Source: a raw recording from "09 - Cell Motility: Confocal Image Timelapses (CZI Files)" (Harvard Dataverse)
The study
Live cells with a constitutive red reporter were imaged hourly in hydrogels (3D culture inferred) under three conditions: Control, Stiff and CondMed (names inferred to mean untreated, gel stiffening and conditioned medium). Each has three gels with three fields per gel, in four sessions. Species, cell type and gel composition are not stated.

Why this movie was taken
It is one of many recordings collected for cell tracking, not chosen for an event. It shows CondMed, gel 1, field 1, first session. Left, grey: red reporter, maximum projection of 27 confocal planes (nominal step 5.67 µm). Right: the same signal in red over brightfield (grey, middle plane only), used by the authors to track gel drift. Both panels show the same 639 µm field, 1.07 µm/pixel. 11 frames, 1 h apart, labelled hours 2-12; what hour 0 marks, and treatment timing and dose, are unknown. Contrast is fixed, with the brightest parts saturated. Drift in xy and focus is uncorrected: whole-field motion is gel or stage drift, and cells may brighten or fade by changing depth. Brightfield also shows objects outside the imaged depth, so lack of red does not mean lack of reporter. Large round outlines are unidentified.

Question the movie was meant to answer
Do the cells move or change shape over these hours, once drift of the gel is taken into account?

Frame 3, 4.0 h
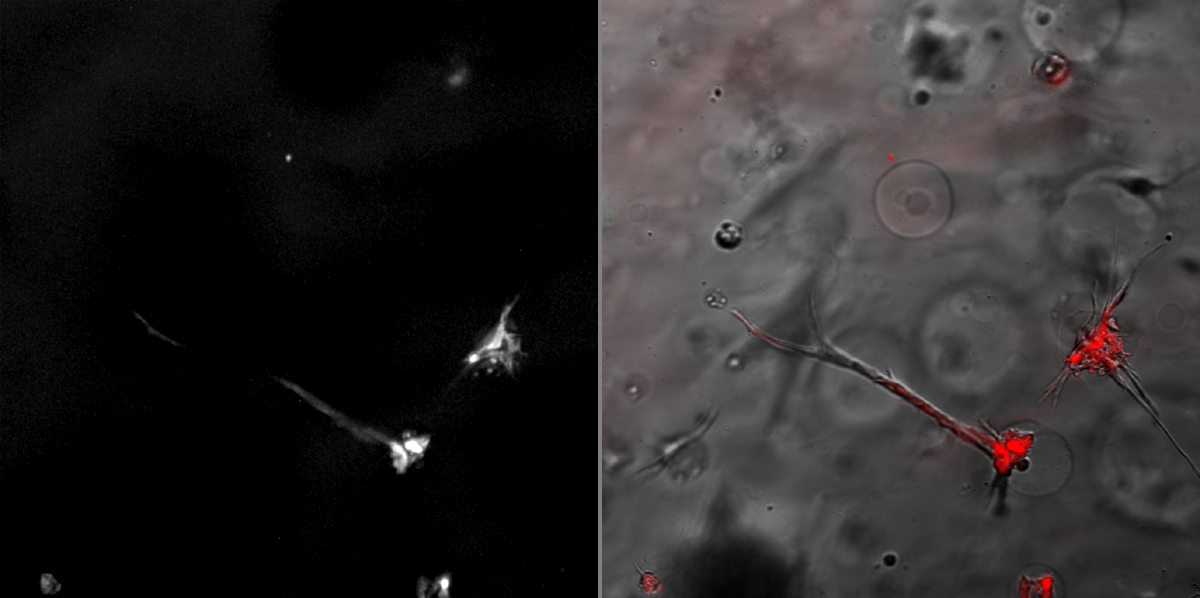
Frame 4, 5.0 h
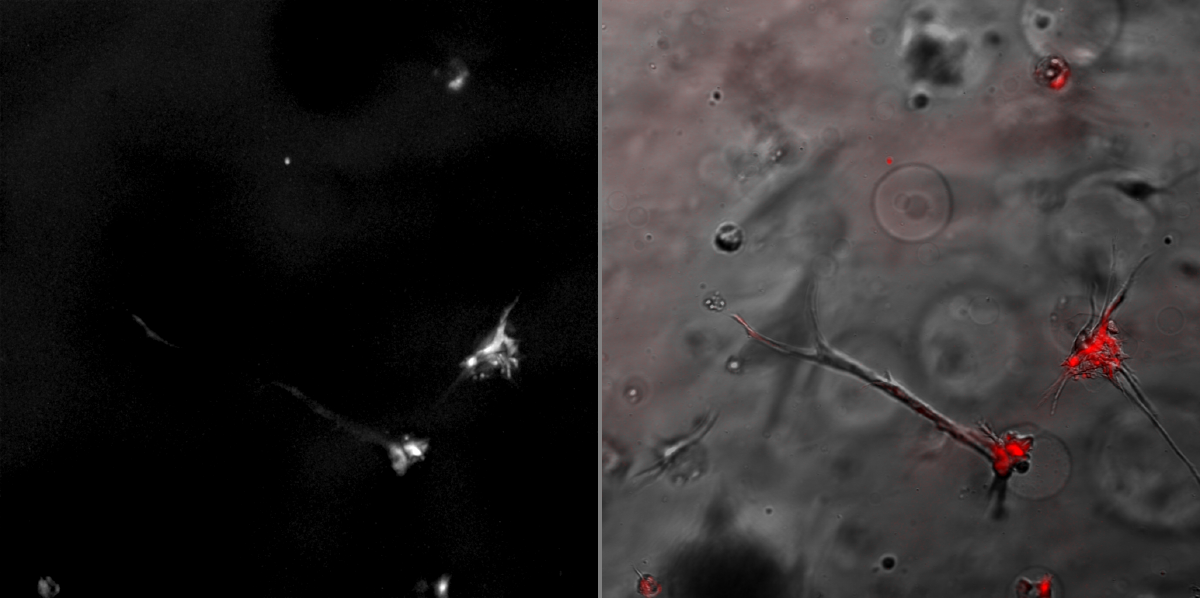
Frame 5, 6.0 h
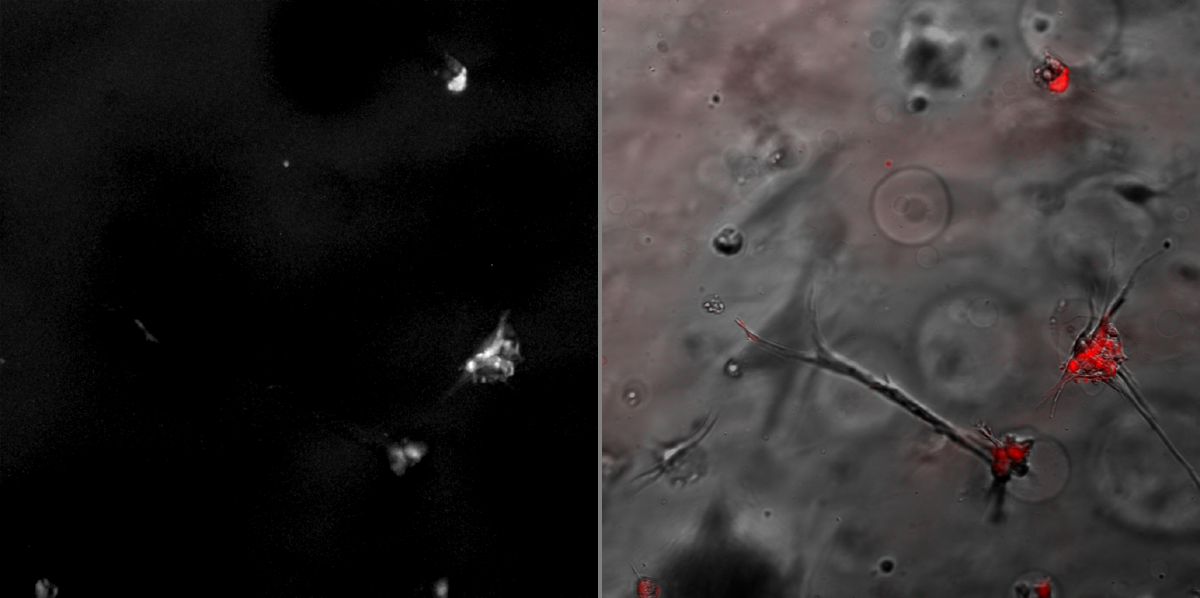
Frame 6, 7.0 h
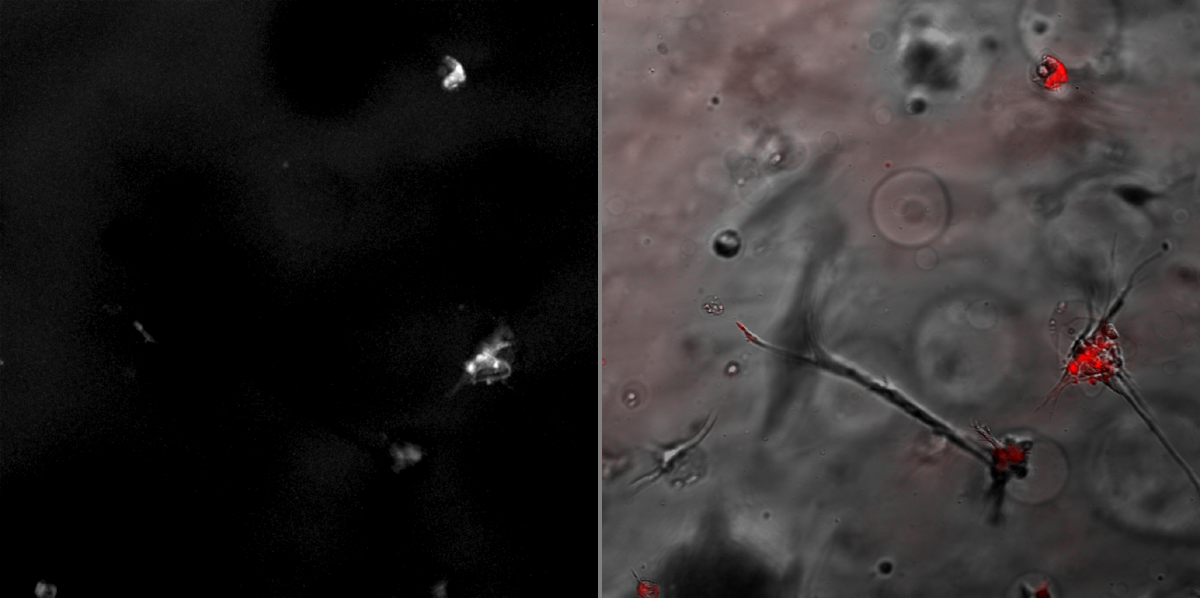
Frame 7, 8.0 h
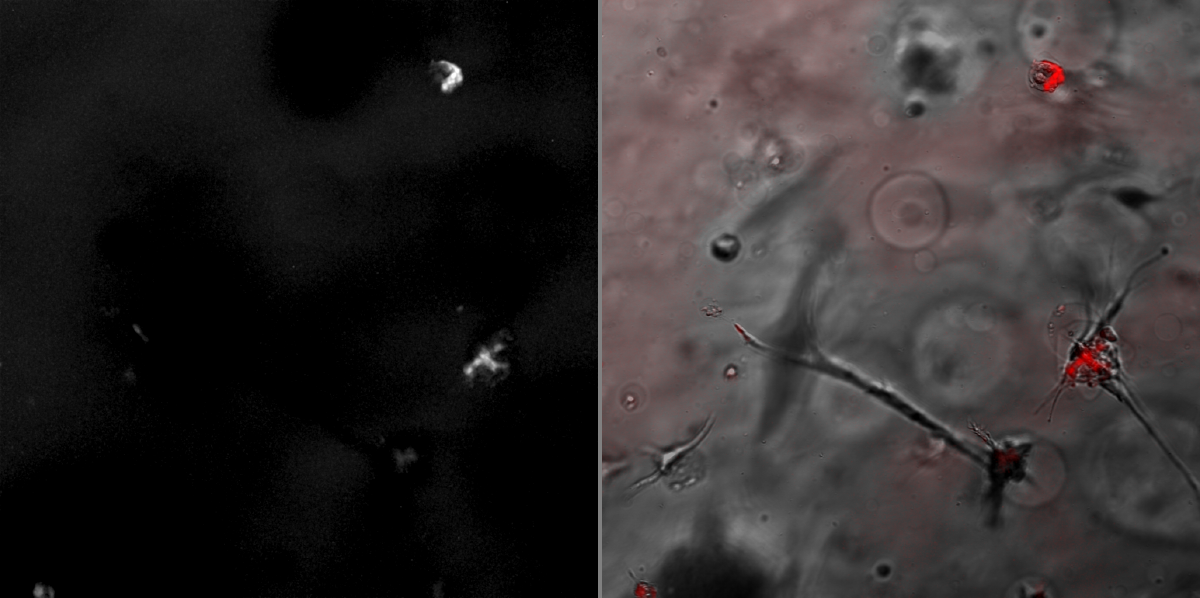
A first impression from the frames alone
Reporter vanishes from cells that stay recognisable in the middle brightfield plane, which simple exit from the stack does not easily explain. Seen: the shaft loses reporter by about 6-7 h, the brightest body by about 9 h and the stellate cell almost completely by 12 h. Brightfield still shows the shaft, both bodies and the main arms, with the shaft and stellate arms fairly crisp at 10-12 h. Arithmetic from the background: 27 planes at a nominal 5.67 µm span about 147 µm, so the middle plane lies about 74 µm inside either face. A cell in focus there should be well inside the reporter stack. Inference: a depth shift needs a wrong nominal step, a brightfield plane that is not central, or a very large brightfield depth of field. Otherwise the cells really lose reporter by membrane leakage, quenching or bleaching, and persistent immobile outlines could be dead or dying cells. The notes favour depth. This geometry weakens that view, although blurring of the bright cell and the gain of signal in small cells still support it. It matters because lost motility would mean something different in dying cells.

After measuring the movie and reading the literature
Cells probably go dark by changing depth
Two red cells in a gel lose almost all their glow over ten hours while their outlines stay visible, and the way the last lit stretch slides to the tip of one arm suggests they are moving out of the imaged depth rather than losing their dye, though the flattened movie cannot prove it.

Two tests that would decide this cannot be run: brightness in each optical plane, because the movie is a maximum projection, and a viability label. One test I could run also went partly against me: red does not follow brightfield sharpness in general (r>0.5 in 3 of 11 boxes).

What is seen. Both named cells (2 of 2) lose their reporter over ten hours while their outlines stay recognisable. The first reader was also right that parts stay fairly sharp: the shaft is no less sharp at 12 h than at 2 h, though less than at its 4 h peak. The body and the upper-right arm clearly blur. With a true 147 µm stack, simple exit would indeed be hard to accept.

What argues for depth is the pattern of loss. On the bright cell's distal arm, the lit stretch slides outward: its rear edge moves from 88 to 11 px from the tip by 9 h, and the tip, dark at 2 h, lights up, peaks at 7 h and darkens by 10 h. Six of six alignments show this; two of two arms in other movies do not. Leakage or bleaching should dim the arm without brightening its tip; a tilted arm crossing a thin layer would do what is seen. Flow of cell contents to the tip could mimic it in this one arm. The stellate cell darkens first above while its lower part brightens, and other objects in the field gain red. In one of five other movies, a stiff gel, three of six tracked objects fade while two brighten.

What argues against. In that stiff gel none of the three fading objects clearly lost brightfield sharpness, and the brightening ring became blurrier. Here, the top-right cell sharpens as it fades and a lower-left cell is sharp but never red. Either the red layer is offset from the brightfield plane, or some cells carry or keep little reporter. I cannot tell which. Steady saturated cells elsewhere make bleaching unlikely as the sole cause, but saturation could hide moderate loss, and total bright area fell late in three of five movies.

Could processing produce it? Projection cannot by itself move a signal, but it discards depth. The fixed contrast with a black floor and saturation can turn a gradual fall into apparent absence, and could make the imaged layer look thinner than it is.

The depth reading is the likeliest (about 82%) for these two cells only; true loss in at least one stays possible (12%). The record already warns of focus drift, and focus drift is well known (nearest opened paper PMC5943362). No source paper was found. Fading in this movie should not by itself be scored as death.

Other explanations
1. True reporter loss, with leakage or death, as main cause in at least one named cell: about 12%. For: outlines and some sharpness persist; dark globules on the stellate cell at 8-12 h; top-right cell sharpens (2.8 to 5.7) as red falls. Against: one arm gains red at its tip; stellate lower part first brightens. Neither excludes death late in the stellate cell.
2. Reporter or cytoplasm moving towards the tip: about 4%. Explains the arm; not tested separately, and less natural for the other objects.
3. Bleaching or falling laser/detector output as sole cause: about 2%. Measured main cells stay near saturation in four other first-session movies, but saturation could hide moderate loss, and total bright area fell late in three of the five: 5374 to 4373, 2058 to 1669 and 4511 to 3656 px. A shared haze rises to 8-9 h and dips at 10 h in the five movies measured.
4. Cells moving themselves in depth rather than gel drift: not separated here; included within the depth reading.
5. Overlay fault: rejected, grey panel also darkens.

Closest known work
PMC5943362 (opened, passages), nearest: focal drift in long time-lapse, 40 µm compensated over a 24 h yeast experiment. Same: slow focus drift. Different: brightfield yeast, no gel, no apparent reporter loss. PMC5499208 (opened, passages): maximum projection can mislead. Same display method; no time course. PMC11456528 (abstract only): up to about 70% loss with depth in 3D specimens. Left as new: only this dataset-specific example; no new biology.

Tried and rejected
My first version said the red layer lies close to the brightfield focus; withdrawn, because the coupling fails in most boxes. Whole-field registered boxes: slipped, since objects move differently. Sharpness from the raw overlay and unmasked sharpness in Stiff gel 2 field 3: contaminated by red; the apparent rise 4.2 to 8.5 in the mid spindle shrank to 3.7-3.9 when masked. Fear that eye-read tip positions made the slide: rejected by six alignments and two control arms.

